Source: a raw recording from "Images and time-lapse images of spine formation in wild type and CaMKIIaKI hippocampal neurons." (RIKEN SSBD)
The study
The authors ask how CaMKIIalpha kinase activity and the small GTPase Rap1 regulate dendritic spines of mouse hippocampal neurons.

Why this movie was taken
It is one of six Rap1 sensor movies, three with the CaMKII inhibitor KN93 and three with its inactive analogue KN92; this is a KN93 session. It shows dendrites and spines of a dissociated neuron culture (16-21 days in vitro, 37 C) expressing the FRET sensor Raichu-Rap1, by confocal time-lapse. KN93 (probably 10 µM) was added 30 min before imaging; no stimulus during the movie is recorded. Colour is the YFP/CFP ratio, inferred to run from dark blue (low Rap1 activity) through cyan, green, yellow and red to white (high); there is no colour bar and the range is unknown. Black lies outside a CFP-threshold mask, so thin or dim processes may falsely break or vanish, and edge ratios are noisy. 13 frames, 30 min apart according to the archive (0 to 6 h, unconfirmed; sessions are described as 4 h); 0.0932 µm per pixel. Any projection or alignment is not recorded.

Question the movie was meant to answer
With CaMKII inhibited, what do Rap1 activity and the shape and number of spines do over several hours, and where along the dendrite?

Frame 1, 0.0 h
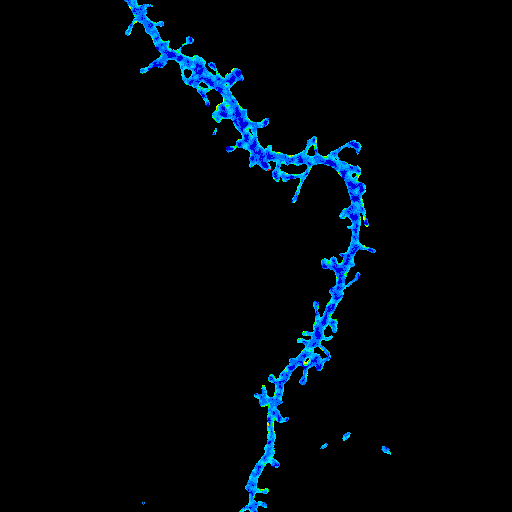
This hippocampal neuron receives most of its excitatory input on dendritic spines, actin-filled protrusions whose heads carry glutamate receptors. Normally, calcium entering through NMDA receptors loads calmodulin, which activates CaMKII; the kinase then strengthens synapses and stabilises spine actin, partly by acting on regulators of small GTPases such as SynGAP, which can switch off Rap1. In other studies of cultured neurons, active Rap1 favours thinner spines and removal of AMPA receptors. KN93 prevents calmodulin from activating CaMKII, so the experiment asks whether losing this drive lets Rap1 activity rise and spines change. Raichu-Rap1 reports the balance between GTP loading and GTP hydrolysis.

At this point, after about 30 min in drug, Rap1 activity is low and nearly even along the dendrite: the shaft and most spine heads sit near the bottom of the ratio scale, and the higher values are mostly scattered pixels on the mask edge, where the ratio is noisy. The dendrite is well spined, with stubby bumps, several headed spines and some long, thin, filopodium-like protrusions near the bend. Small loops are probably neighbouring protrusions that overlap, and detached pieces may be spine heads whose necks fall below threshold. Without a pre-drug frame, KN93's early effect cannot be judged.

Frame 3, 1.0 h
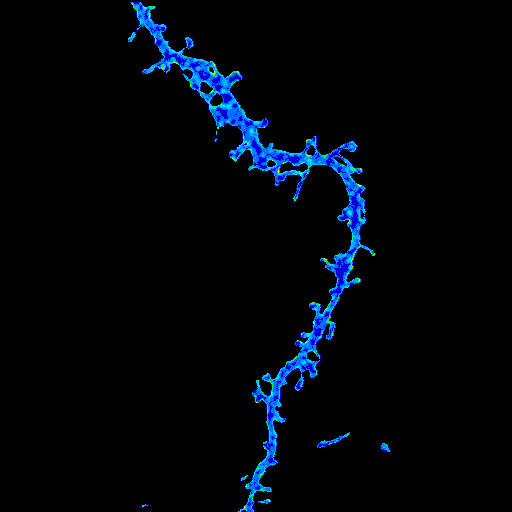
Rap1 activity stays at the low end of the sensor's scale through the first imaged hour, with no sustained rise in shaft or spine heads. So continued CaMKII inhibition has not yet visibly shifted Rap1's balance, although the scale is uncalibrated, so the fraction of Rap1 in its inactive, GDP-bound state is unknown, and any shift during the 30 min before imaging would have been missed.

Spines do remodel, while the dendrite keeps most of them. The hooked protrusion at the bend straightens into a headed one between 0.5 and 1.0 h, a long thin spine beyond the bend shortens slightly, and another further along fills out its narrow tip into a head that bends over. The long filopodium-like protrusion before the bend persists. Such reshaping probably reflects ordinary actin turnover, and this session alone cannot credit it to the drug. The upper dendrite looks broader and more perforated, probably because spines lie against the shaft, though focus or threshold could contribute. Likewise, the fragments joining nearby suggest a dim neurite crossing threshold rather than growth.

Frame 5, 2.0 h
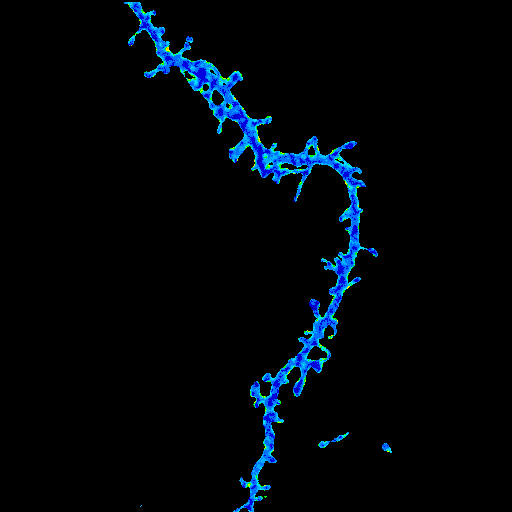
Rap1 activity still sits low on the sensor's scale about 2.5 h into KN93, in shaft and spine heads alike. Edge ratios jump at 1.5 h and are still raised at 2.0 h, but the interior of shaft and spines hardly moves, and the jump comes as the visible outline shrinks, so it looks like edge noise rather than a wave of Rap1 activation. So far, CaMKII inhibition alone is not visibly raising Rap1 activity.

The dendrite keeps most of its spines but reshapes several. Just past the bend, a thin, headless protrusion gains a bulbous tip; further along, one spine rounds up its head, now about 0.9 µm wide, while another lengthens and thickens into a long club. In contrast, a protrusion lying against the outer side of the bend has shrunk to a small bump. Gains and losses side by side suggest local actin turnover rather than general collapse or thinning, though the drug could still be altering its rate.

Near the upper dendrite, a previously detached head now shows its neck, supporting the earlier reading of sub-threshold necks.

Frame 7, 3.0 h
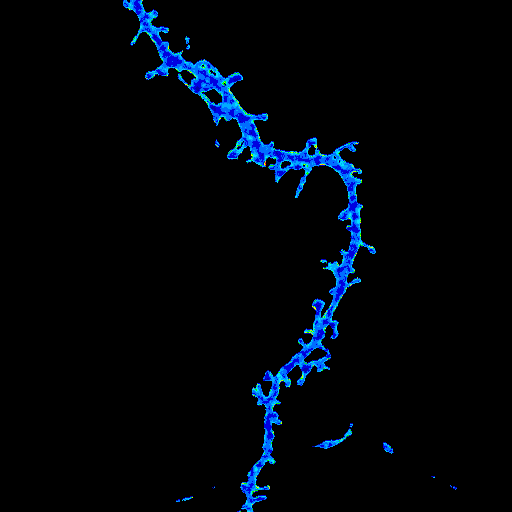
Rap1 activity remains low on the sensor's scale about 3.5 h into KN93, and spines that change shape show no sustained rise of their own. At this resolution, then, remodelling proceeds without a detectable local change in Rap1 activity.

The neuron keeps most of its spines but continues to reshape them individually. At the outer bend, a headed spine holds its rounded tip until 2.5 h, then becomes thin and hooked by 3.0 h. Further along, the long club-shaped spine curves until its tip meets a small bump on the shaft at 2.5 h; by 3.0 h the two are apart, with the club shortened by about a third, from 2.9 to 1.8 µm, and the bump drawn out into a stub. A hooked neighbour thickens. The filopodium-like protrusion before the bend persists without maturing a clear head. Actin disassembly in some spines and assembly in others probably explains this mix; in other cultured hippocampal neurons, actin mobility is also set spine by spine (PMC4736993).

On the upper dendrite, two thin protrusions now appear as detached tips. Both had shown their necks at 2.0 h, so thinning or dimming is likelier than true severing.

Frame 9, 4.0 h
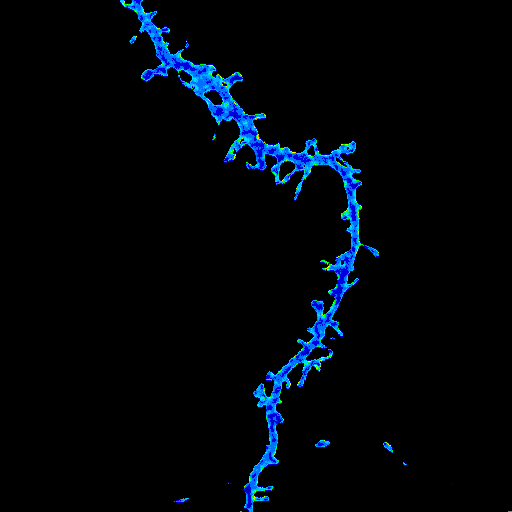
Rap1 activity remains low about 4.5 h into KN93, with shaft and larger spine heads still near the bottom of the sensor's scale. The filopodium-like protrusion before the bend reads somewhat higher at 3.5 h and eases only partly by 4.0 h, but it has read as high before and its length is unchanged, so this is no evidence of sustained Rap1 activation.

Spine shape changes remain reversible. The outer-bend spine that had become thin and hooked regains a broad head by 4.0 h, mostly after 3.5 h, so its earlier thinning was not commitment to loss. Before the bend, a club-shaped spine narrows to a pointed tip, a neighbouring stub extends a hooked process, and the gap between adjoining protrusions widens into a long loop. Beyond the bend, a hooked spine straightens and thins. Actin is probably still being assembled and disassembled spine by spine, despite CaMKII inhibition.

Most spines persist. One thin upper protrusion now leaves only a detached tip, probably because its neck dropped below threshold.

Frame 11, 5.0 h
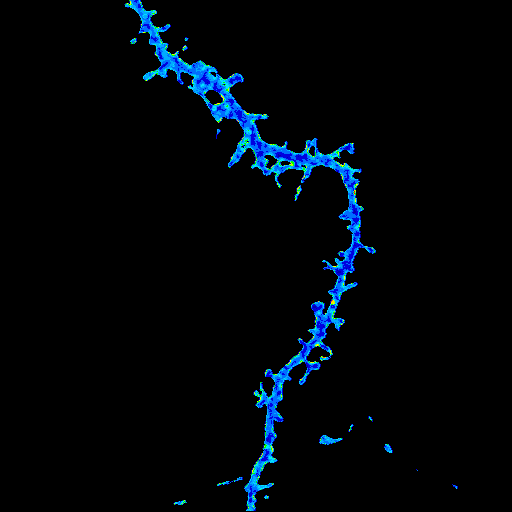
Rap1 activity remains low about 5.5 h into KN93: shaft and larger spine heads stay near the bottom of the sensor's scale. The distal filopodium-like protrusion before the bend reads higher at 5.0 h, but its middle has fallen below threshold at the same time, so a thin, dim process with a noisy ratio is likelier than local Rap1 activation or true severing.

The dendrite still remodels its spines individually. Beside that protrusion, the long loop collapses into a compact club by 4.5 h, then a thin hooked process extends as neighbouring protrusions meet in a bridge, much as they did in the first hours, probably by overlap rather than fusion. A pointed spine nearby becomes blunt, then tapers again, while the outer-bend spine loses its broad head, so its recovery at 4.0 h was temporary. Further along, one large headed spine tilts at 4.5 h but keeps its size. Actin turnover therefore probably continues unevenly, with some heads stable and others fluctuating, and no general spine loss.

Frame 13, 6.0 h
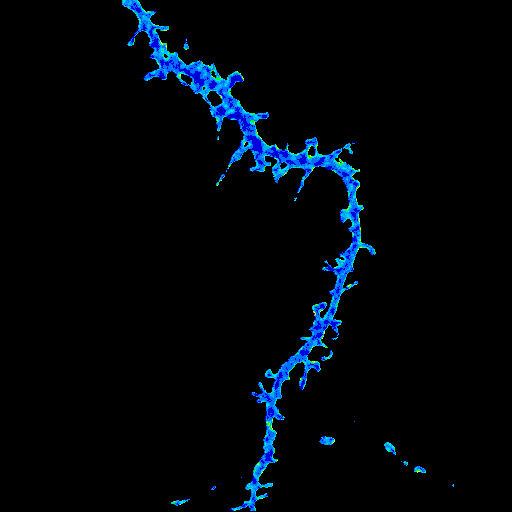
Rap1 activity remains low about 6.5 h into KN93, with shaft and most spine heads still near the bottom of the sensor's scale. The filopodium-like protrusion before the bend reconnects at 5.5 h with a low ratio, supporting noise and dimming over local Rap1 activation or severing at 5.0 h; its tip drops out again at 6.0 h without any rise.

The dendrite keeps remodelling spine by spine. Before the bend, the pointed spine shortens to a blunt stub by 5.5 h, then a long, thin, filopodium-like process reaches nearly 3 µm further by 6.0 h, probably by renewed actin assembly. The nearby bridge opens, as expected if its protrusions were overlapping rather than fused. Further along, the large headed spine bends its head over into a hook, as it did at 1.0 h, but keeps most of its size: its outline is still about twice that at the start.

Most spines persist, and an upper detached tip regains its neck. Over this session, CaMKII inhibition therefore accompanies ongoing remodelling without a sustained Rap1 rise or broad spine loss; KN92 sessions are needed to judge the drug's effect.

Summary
Dendritic spines hold excitatory synapses on actin scaffolds that are continually built and dismantled. Calcium-calmodulin activates CaMKII, which helps stabilise them and influences small GTPases, including Rap1; KN93 blocks that activation. In this neuron, Raichu-Rap1 reads low in shaft and spine heads from 0 to 6 h, about 0.5 to 6.5 h into the drug by archive timing. The scale is uncalibrated, so the fraction of inactive Rap1 is unknown. Edge ratios rise and fall repeatedly (high at 0, 1.5, 2.0 and 5.5 h), mostly when the visible outline shrinks, and a thin filopodium-like protrusion reads higher at times, including 3.5 and 5.0 h; both probably reflect noise.

The dendrite keeps most of its spines while their shapes fluctuate. The outer-bend spine is headed until 2.5 h, thin and hooked at 3.0 h, broad again at 4.0 h, then thin. Beyond the bend, another spine about doubles its outline by 2.0 h (0.5 to 1.0 µm²) and stays large to 6.0 h, although its head bends over at the end. Before the bend, a club-shaped spine becomes pointed at 4.0 h and blunt at 5.5 h, then a thin process reaches nearly 3 µm further by 6.0 h. Spine-by-spine actin turnover probably drives these changes.

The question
The movie answers partly. With KN93 present, Rap1 shows no sustained rise and no clear proximal-distal pattern. Spines read higher than the shaft core only because they are thin; at equal distance from the edge the two match. A rough protrusion count varies between 24 and 35 per frame with no decline, but masked necks make single gains and losses uncertain. Shape changes occur along the whole dendrite. Some spines end thinner and at least one ends larger, so there is no general thinning. Two KN92 sessions, shown on a colour scale that may differ, also read low and reshape a similar share of their spine outline per 30 min (about 0.5, against 0.54 here; other KN93 sessions 0.36 and 0.49). Nothing here is therefore distinctive of CaMKII inhibition, but so few sessions without pre-drug frames cannot exclude an effect. KN93 also has off-target effects in other work, including on ion channels.

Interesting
First, a blunt spine seems to extend a filopodium-like process by 6.0 h. A mature-looking spine may return to exploratory growth, perhaps after losing its presynaptic partner. I am confident of the shape change, but not of its cause; an overlapping thin process is possible. Imaging actin with PSD-95 and a presynaptic marker, at shorter intervals, would test this.

Second, the paired protrusions forming a small loop just before the bend persist from 0 to 6 h while neighbours fluctuate, although the ring opens at 1.5, 4.5 and 5.5 h. They might contact a common axon, or share local stabilisation. I am fairly sure of the persistence, and unsure whether they touch. Super-resolution imaging or electron microscopy of the same site would tell.

Third, a spine enlarges and stays large for hours in KN93 without a visible lasting Rap1 change of its own. Other regulators, such as Rac1, RhoA or cofilin, may drive this; in hippocampal slices, Rac1 activation enlarges spines even when CaMKII is inhibited (PMC12658306). My confidence is moderate to low, because 30 min sampling and edge noise could hide brief signals. Faster FRET imaging with a Rap1-insensitive control sensor, then Rap1 knockdown, would test it.

